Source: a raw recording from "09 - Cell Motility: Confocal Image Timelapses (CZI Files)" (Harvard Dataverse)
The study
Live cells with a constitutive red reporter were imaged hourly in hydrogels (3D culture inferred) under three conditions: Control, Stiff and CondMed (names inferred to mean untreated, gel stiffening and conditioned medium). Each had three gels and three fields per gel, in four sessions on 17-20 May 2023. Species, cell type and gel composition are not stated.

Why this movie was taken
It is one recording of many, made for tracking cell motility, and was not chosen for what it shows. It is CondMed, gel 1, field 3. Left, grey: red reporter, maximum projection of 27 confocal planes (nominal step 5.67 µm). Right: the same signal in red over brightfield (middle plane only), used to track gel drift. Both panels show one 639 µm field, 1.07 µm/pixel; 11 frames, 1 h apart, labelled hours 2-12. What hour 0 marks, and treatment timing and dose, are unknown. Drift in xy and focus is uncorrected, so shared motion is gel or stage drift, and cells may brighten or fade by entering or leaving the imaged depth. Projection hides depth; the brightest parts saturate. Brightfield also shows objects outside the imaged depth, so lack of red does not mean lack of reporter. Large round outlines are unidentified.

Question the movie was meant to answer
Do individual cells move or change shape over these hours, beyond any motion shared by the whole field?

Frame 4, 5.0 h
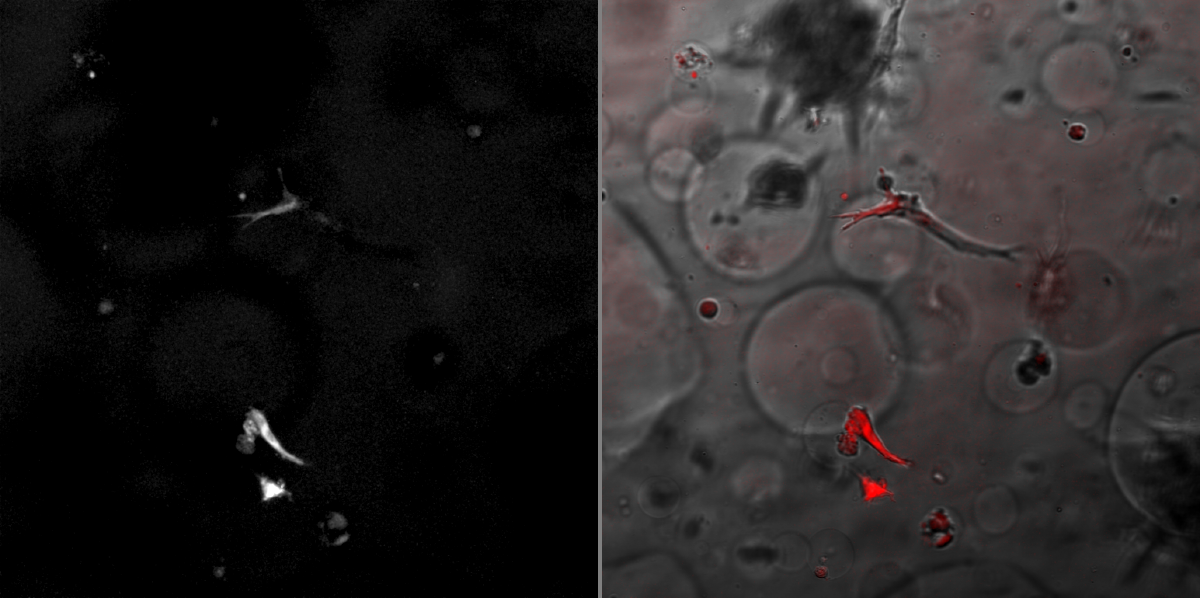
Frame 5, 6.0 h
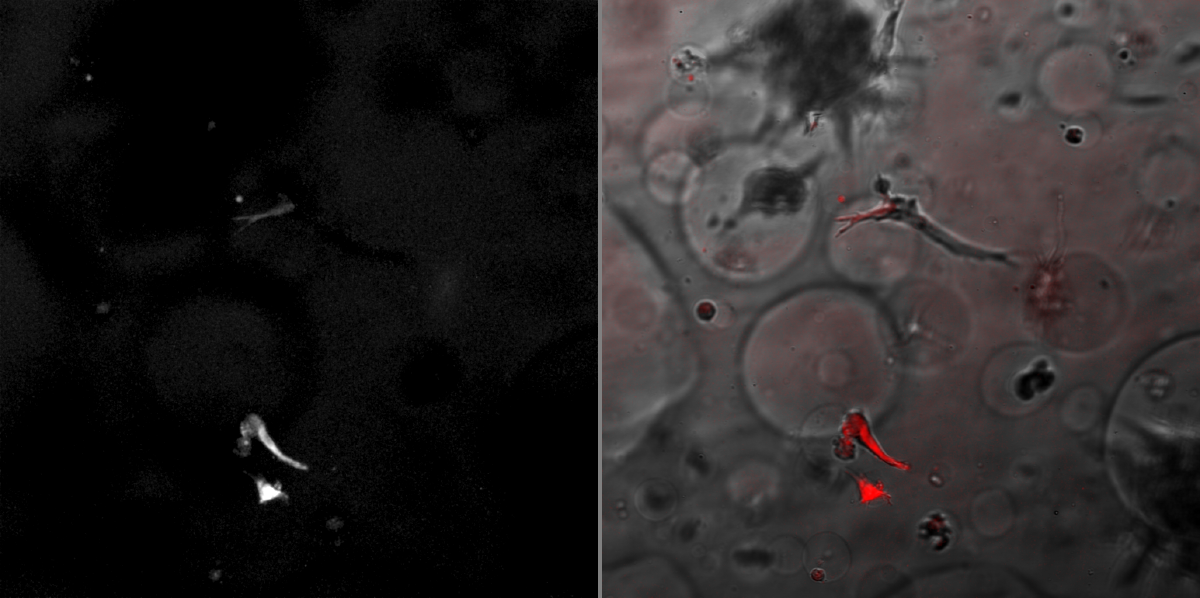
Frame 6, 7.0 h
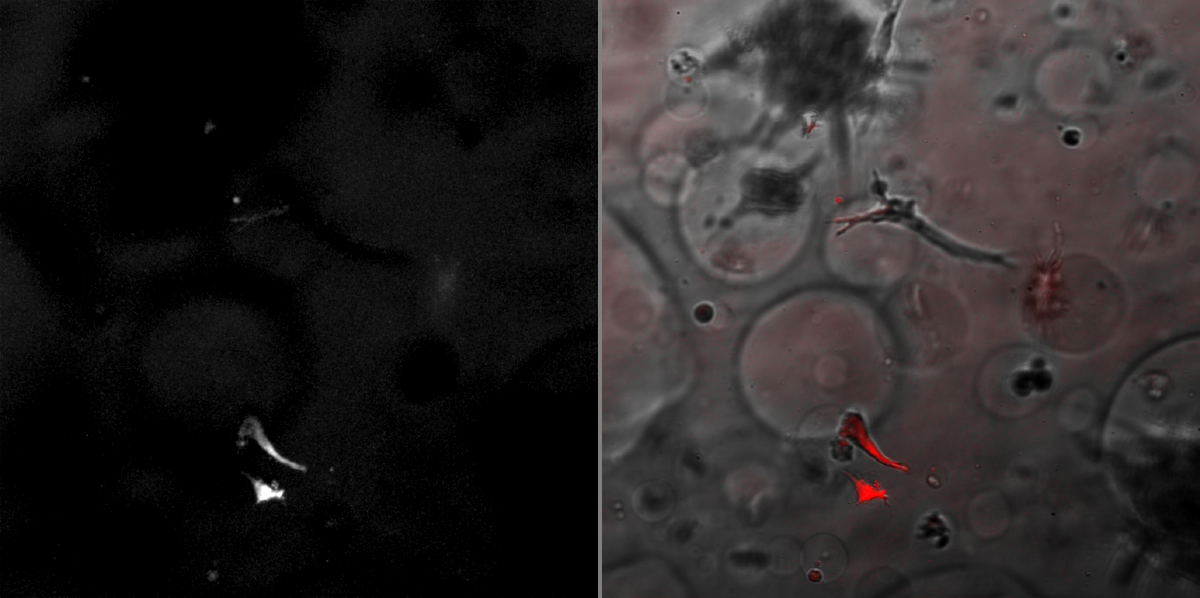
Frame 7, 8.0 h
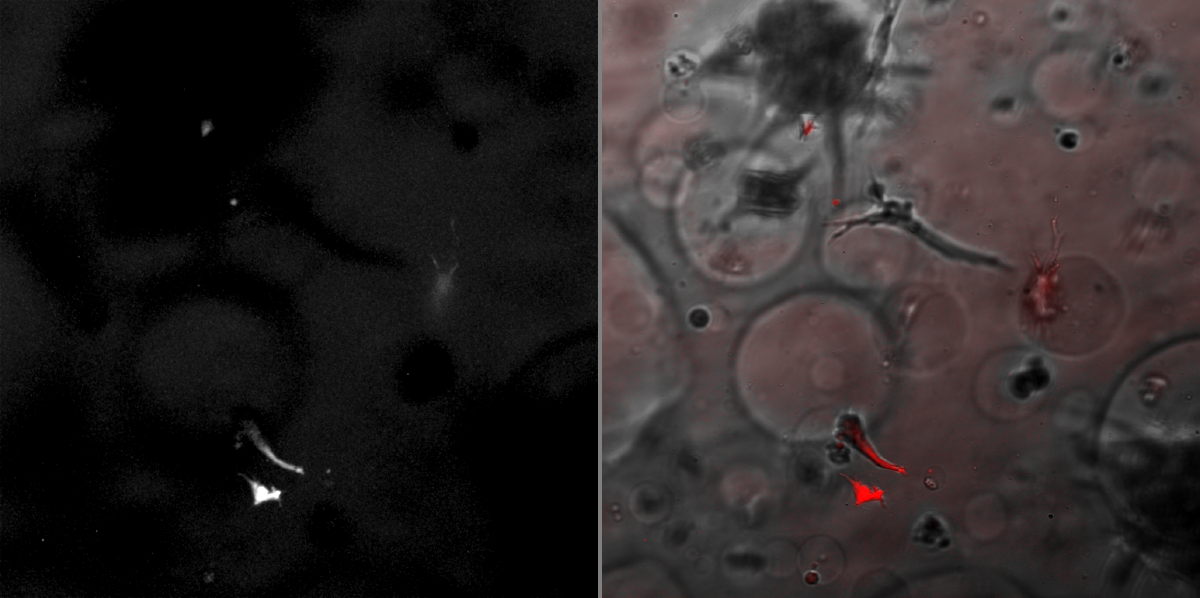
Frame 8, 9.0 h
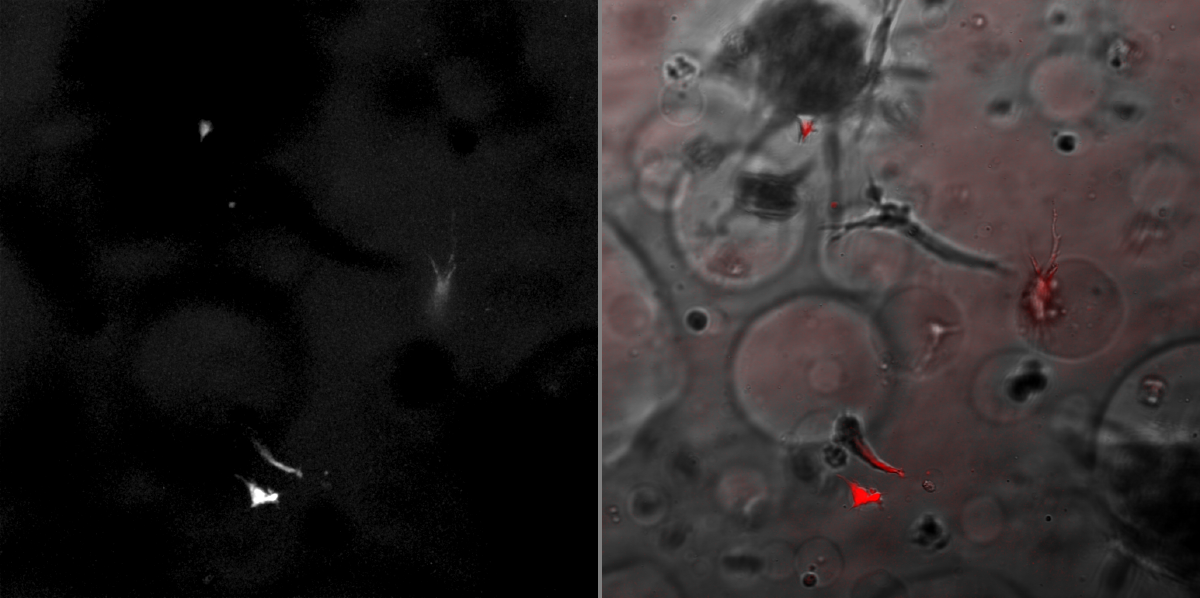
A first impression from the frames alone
A pocket-confined cell shuttles fast, switches shape and reverses, with almost no net travel. Seen: the cell moves about 12-36 µm beyond shared drift each hour, changes between curved, star and spindle forms, and ends only about 30 µm from its start while cells in the surrounding gel stay put. At 10-11 h the body moves toward the wall where its tail ends and the tail shortens; at 12 h it leaves again. Inference: without mesh to grip or degrade, it may attach to the wall, pull, release and repolarize. Turning in a loose or fluid-filled pocket is the main rival.

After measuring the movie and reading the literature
A cell hops around inside a gel pocket
A small cell in a round hole in a gel moves up to about 36 micrometres an hour and changes shape while neighbouring cells stay put, but its apparent back-and-forth, and the idea that it pulls itself along by its arms, are no better than chance in these hourly pictures.

Two tests bearing on the proposed mechanism came out against it. Protrusions do not predict where the cell goes next: 3 of 6 testable moves followed a visible tip, against 2.1-2.2 expected by chance (P 0.34-0.40). And the order of positions is like a random one: path 181 µm against 186 shuffled, mean turn cosine -0.43 against -0.41. So attach-pull-release is not demonstrated, and 'little net travel' and 'reversal' follow from being confined and sampled hourly.

The movement itself is real. In the main movie a small cell sits in a round pocket of about 53 µm radius below and right of the central cell, seen in brightfield only. After removing shared drift, it goes from long-armed to arc, star, thin curve, spindle, three-pointed form, body with one tail, and two-ended spindle. Its steps are 5-11 µm per hour until 4 h, then 11-36. A wall bead moves at most 2 µm per hour, and two gel-embedded cells at most 3.9.

Two of eight tracked pocket objects, cells or clusters, moved this way. The second, red-labelled and in another field of the same gel, moved up to 30 µm per hour, rounded, elongated and rounded again, then rested on the wall while its arm swept and forked. Six others did not clearly do so, including the Control pocket cell at 0.1-1.9 µm per hour. A pocket alone is therefore not sufficient, and nothing can be said about conditions.

Active movement is the best explanation. Passive stirring is less likely because protrusions change in number and a speck in the pocket outline stayed within 1.4 µm per hour at 5-8 h, but its depth is unknown and rotation matching could not decide. Brightfield is a single plane and focus drifts, so part of the shape change, and the apparent start of movement at 5 h, could come from depth. Focus cannot easily make 11-36 µm steps beside still landmarks. The 7 h position is uncertain.

The pockets may be former gas bubbles: in a Stiff movie a large black sphere clears between 10 and 12 h, leaving a round outline with a spread cell within it in projection. That is an inference.

The nearest known work is PMC5323878, opened: stem cells in concave pits extend across free space and pull the body over in fast, twitchy steps. What remains new here is only the smaller pocket inside a gel. The record reports none of this and no paper was found. The practical point is that pocket cells could inflate motility averages meant for cells in gel.

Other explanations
1) Passive turning or stirring in loose liquid (about 12%). For: rigid matching allowing rotation is high for 8-12 h (0.74-0.83). Against, weakly: protrusion count changes; a speck projected inside the pocket moved at most 1.4 µm per hour at 5-8 h while the cell moved 11-35 µm, but its depth is unknown and it may be on the wall. The matching test cannot decide, since consecutive and non-consecutive frames match equally (0.68 vs 0.67, SD 0.09). 2) Drift or focus change as the cause of the translation (under 5%): drift removed, landmarks within 2-4 µm. Focus drift sharpens the cell by 9-12 h and may explain part of the shape change and the apparent onset of movement at 5 h. 3) Crawling over the wall at different depths (about 35%, a form of active movement): single-plane brightfield cannot separate this from crossing the hole. 4) A different, faster cell type (about 10%): cell type is not recorded. 5) Two cells mistaken for one (about 5%): one body is visible in every frame but 7 h.

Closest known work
Nearest, opened: PMC5323878 (Werner et al. 2016). hMSCs on concave spherical pits 250-750 µm across send long extensions over free space, attach far away, then pull the body across: 'extend-and-pull', 'fast but twitchy'. Mean speed 3.7 nm/s (13 µm/h by my conversion); here 22 µm/h (path over 10 h, one cell). Same: concave wall, long arms, uneven fast steps. Differs: open polymer pits, known cell type, 3D imaging showing the cycle. Left as new: only a smaller (about 107 µm) rounded pocket within a hydrogel, with one cell plus one repeat. PMC11549968 (opened): NIH 3T3 cells collectively filling PDMS microcavities over days. PMC6162274 (abstract only): curvotaxis into concave valleys. PMC12392504 (abstract only): MDA-MB-231 cells hopping persistently between two adhesive squares in 2D. PMC10257650 (abstract only): cell-laden GelMA made porous with air bubbles.

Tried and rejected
Protrusion-predicts-move test against two chance models: negative. Order test for reversal: negative. Rigid matching as a test of turning: not diagnostic, and its rotated-copy control failed for one pair. Wall pull by polar profile: no local pull seen, but no positive control was run. First automatic track of the second pocket cell jumped to a bright neighbour at 11-12 h; redone with a ring mask. Template matching of dark, defocused bodies: unreliable, replaced by weighted centroids. Speck tracking failed outside 5-8 h. Red reporter for depth: no distinguishing signal.

